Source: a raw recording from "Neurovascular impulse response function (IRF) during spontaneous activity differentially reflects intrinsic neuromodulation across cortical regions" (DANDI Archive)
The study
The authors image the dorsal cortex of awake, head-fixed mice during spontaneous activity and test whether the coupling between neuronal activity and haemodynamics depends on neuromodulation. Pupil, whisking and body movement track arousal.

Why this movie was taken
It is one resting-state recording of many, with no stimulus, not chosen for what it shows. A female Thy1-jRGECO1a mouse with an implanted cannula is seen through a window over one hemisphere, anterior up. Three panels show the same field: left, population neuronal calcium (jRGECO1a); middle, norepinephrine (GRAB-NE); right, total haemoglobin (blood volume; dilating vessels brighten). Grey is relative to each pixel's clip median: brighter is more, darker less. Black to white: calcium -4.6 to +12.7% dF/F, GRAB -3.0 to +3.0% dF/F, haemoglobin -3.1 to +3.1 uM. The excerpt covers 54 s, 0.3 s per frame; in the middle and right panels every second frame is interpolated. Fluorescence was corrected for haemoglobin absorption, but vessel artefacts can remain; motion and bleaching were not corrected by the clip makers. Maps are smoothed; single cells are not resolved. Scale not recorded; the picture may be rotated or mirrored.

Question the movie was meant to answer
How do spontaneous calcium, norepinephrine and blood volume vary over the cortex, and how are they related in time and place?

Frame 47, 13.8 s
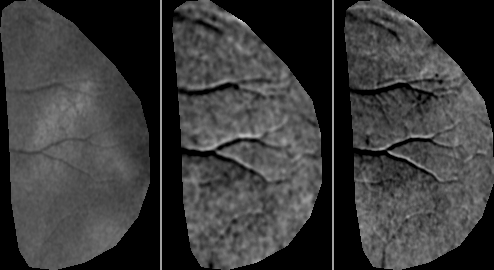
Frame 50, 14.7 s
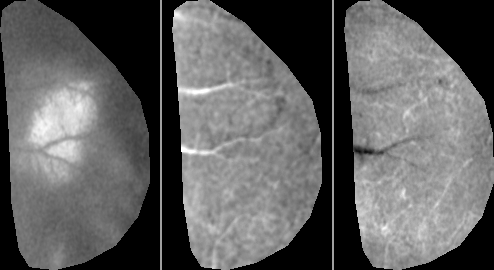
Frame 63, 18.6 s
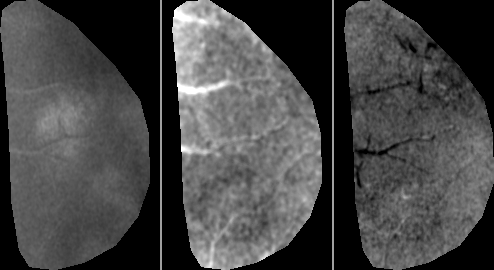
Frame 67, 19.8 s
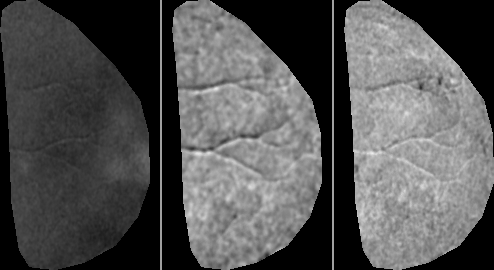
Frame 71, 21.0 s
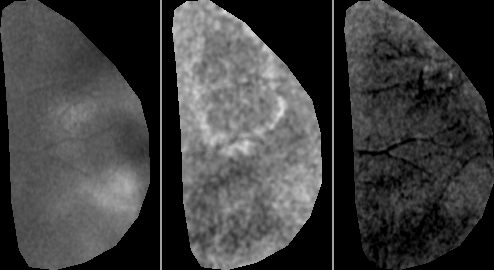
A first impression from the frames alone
One tiny vessel segment keeps its own state: blood-rich for the first half, then blood-poor. Seen: a compact hook stands brighter than its surroundings at 7.5, 14.7, 15.3, 18.3, 18.6, 21.6, 26.1, 27.6, 28.5, 29.1, 32.4 and 36.0 s, even at 18.6 s when large vessels are depleted. It is briefly dark at 35.4 s. From about 41.4 s the same site is mostly dark (43.2, 44.4, 47.7, 53.7, 54.0 s), and at 47.7 s it is an isolated dark spot in otherwise near-median tissue, with a wider dark halo in GRAB-NE. No matching compact calcium focus is visible. The notes do not mention it. Inference: this could be a penetrating arteriole or short pial segment with slow autonomous vasomotion or a change in tone, coupled to a small tissue column. A focus, pulsation or surface-debris effect is also possible.

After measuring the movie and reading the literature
One small brain vessel loses blood mid-recording
In one of three recordings of one resting mouse, a tiny hook-shaped vessel whose blood content rose and fell with the tissue around it dropped once, at about 41 seconds, to a lower average level than that tissue for the last 13 seconds of the clip.

The tests that would settle this could not be run. Whether the vessel narrowed needs its diameter, its flow and each reflectance wavelength, over the full recording; I had processed maps for 54 s. What follows is one step, at one site, in one of three clips of one mouse.

Small vessels on the cortex widen and narrow every few seconds. One of them, a short hook in posterior cortex, stands out here. It is real and its contrast with a surrounding ring has the stated sign at all 18 times the reader named.

The reading of two fixed states is too strong. Before 40.8 s the hook is darker than its surround in 19 of 68 true frames. It moves with the surround (r 0.95, no lag) but about 1.5 times as strongly. That gain does not prove an artery: presumed arteries show 1.34-1.39, a large vein 1.27.

The late fall is better supported. From 40.8 s the hook is darker in 21 of 23 frames, about 1.0 uM below what the surround predicts, with a partial recovery at 44-46 s. None of 5626 overlapping placements of the mask elsewhere shows a step as large. Site and time were chosen by eye.

Several measurements weaken it. Pupil, whisking and movement reduce the step to 0.84 uM, vein-map components to 0.61, both together to 0.50; vein edges also shift slightly at that time. Direct edge signals do not reduce it, so a simple sideways shift is unlikely, but focus is not excluded.

Processing matters. Median subtraction makes the early part look brighter than it is. Half of the haemoglobin frames are interpolated and were dropped; the step is in both halves of the true frames (-0.90, -1.15) and in plain discs, so interpolation or mask shape did not create it. The 54 s excerpt may have cut a slow oscillation into a step; I cannot test that. The dark halo in the norepinephrine panel copies haemoglobin at r 0.96 and is probably imperfect correction, not a coupled tissue column.

Neither of two other clips of this mouse repeats it (-0.22 uM each), though planted steps were detected. Vessels elsewhere step by about 1 uM or more in 3 of 5 other clips, so the kind of event is ordinary.

The likeliest account is a small vessel with ordinary vasomotion and one local fall in tone or filling; type and cause are untested. The nearest paper opened, PMC12096159, measures vasomotion in single pial arterioles; only the abrupt single drop is left as new. The source paper was not found.

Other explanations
1. Tissue shift or focus change (about 20%). For: vein components, which mix shift and true dilation, reduce the step from 1.02 to 0.61 uM, and vein-edge signals also change at 40.8 s by 0.3-0.6 uM. Against: those edge signals correlate only -0.12 to -0.17 with d and do not reduce the step (-1.05); the hook stays the largest of 5627 placements. Focus alone was not separately testable.

2. Reflectance error, or a dural or healing vessel above cortex (about 15%). For: vivid only in this clip; other short anterior segments are vivid here too; GRAB and calcium carry same-sign residuals, as an over-large haemoglobin correction would give. Against: a vessel is there in other6; posterior tissue generally shows the same GRAB residual. Raw wavelengths not available.

3. Arousal or local neural or norepinephrine cause (about 10%). For: pupil correlates -0.35 with d and behaviour reduces the step to 0.84; GRAB r 0.96 and calcium r 0.60 at the hook. Against: GRAB copying haemoglobin this closely is better read as a correction residual (inference).

4. Chance slow fluctuation plus median subtraction (about 5%). Against: rank and p above. For: post hoc choice.

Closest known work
Nearest: PMC12096159 (opened), two-photon spontaneous vasomotion (about 0.1 Hz) of individual pial arterioles in unanaesthetised mice. Same: spontaneous fluctuation measured vessel by vessel. Differs: diameters over months; the passages read describe no sudden local drop. What is left as new is only one abrupt local drop in one vessel in one clip.

PMC9481242 (opened): optogenetic constriction confined to tens of microns, neighbouring branches independent. Same: a tiny segment can change tone alone. Differs: imposed.

PMC11023696 (opened): spontaneous seconds-scale vasomotion in mouse cortex, widefield. Differs: stimulus entrainment, global synchrony.

PMC4922613 (opened): local plus global haemodynamics in awake mice; fitted weights differed strongly between vessels and nearby pixels. Differs: no single-segment step.

PMC11177117 (opened): a two-fluorescence, two-reflectance system with haemoglobin correction of green fluorescence; relevant to the GRAB residual.

PMC4181491 (search abstract only, a check, not opened): most dural vessels constrict in locomotion, a lead for rival 2. PMC6971292 (search abstract only, a check, not opened): precapillary sphincters.

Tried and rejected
Two steady states: rejected for the early part (19 of 68 true frames negative). Autonomous oscillation: rejected, in step with the annulus. A kind of event unique to this site: rejected, steps of about 1 uM occur at vessels in 3 of 5 other clips. Gain as proof of an artery: rejected, a vein has 1.27. Dark GRAB halo as norepinephrine: not supported. Pure sideways shift: three vein-edge signals do not reduce the step. Interpolated frames were found and dropped from the fits. The first cross-movie null run printed only warnings and was repeated.

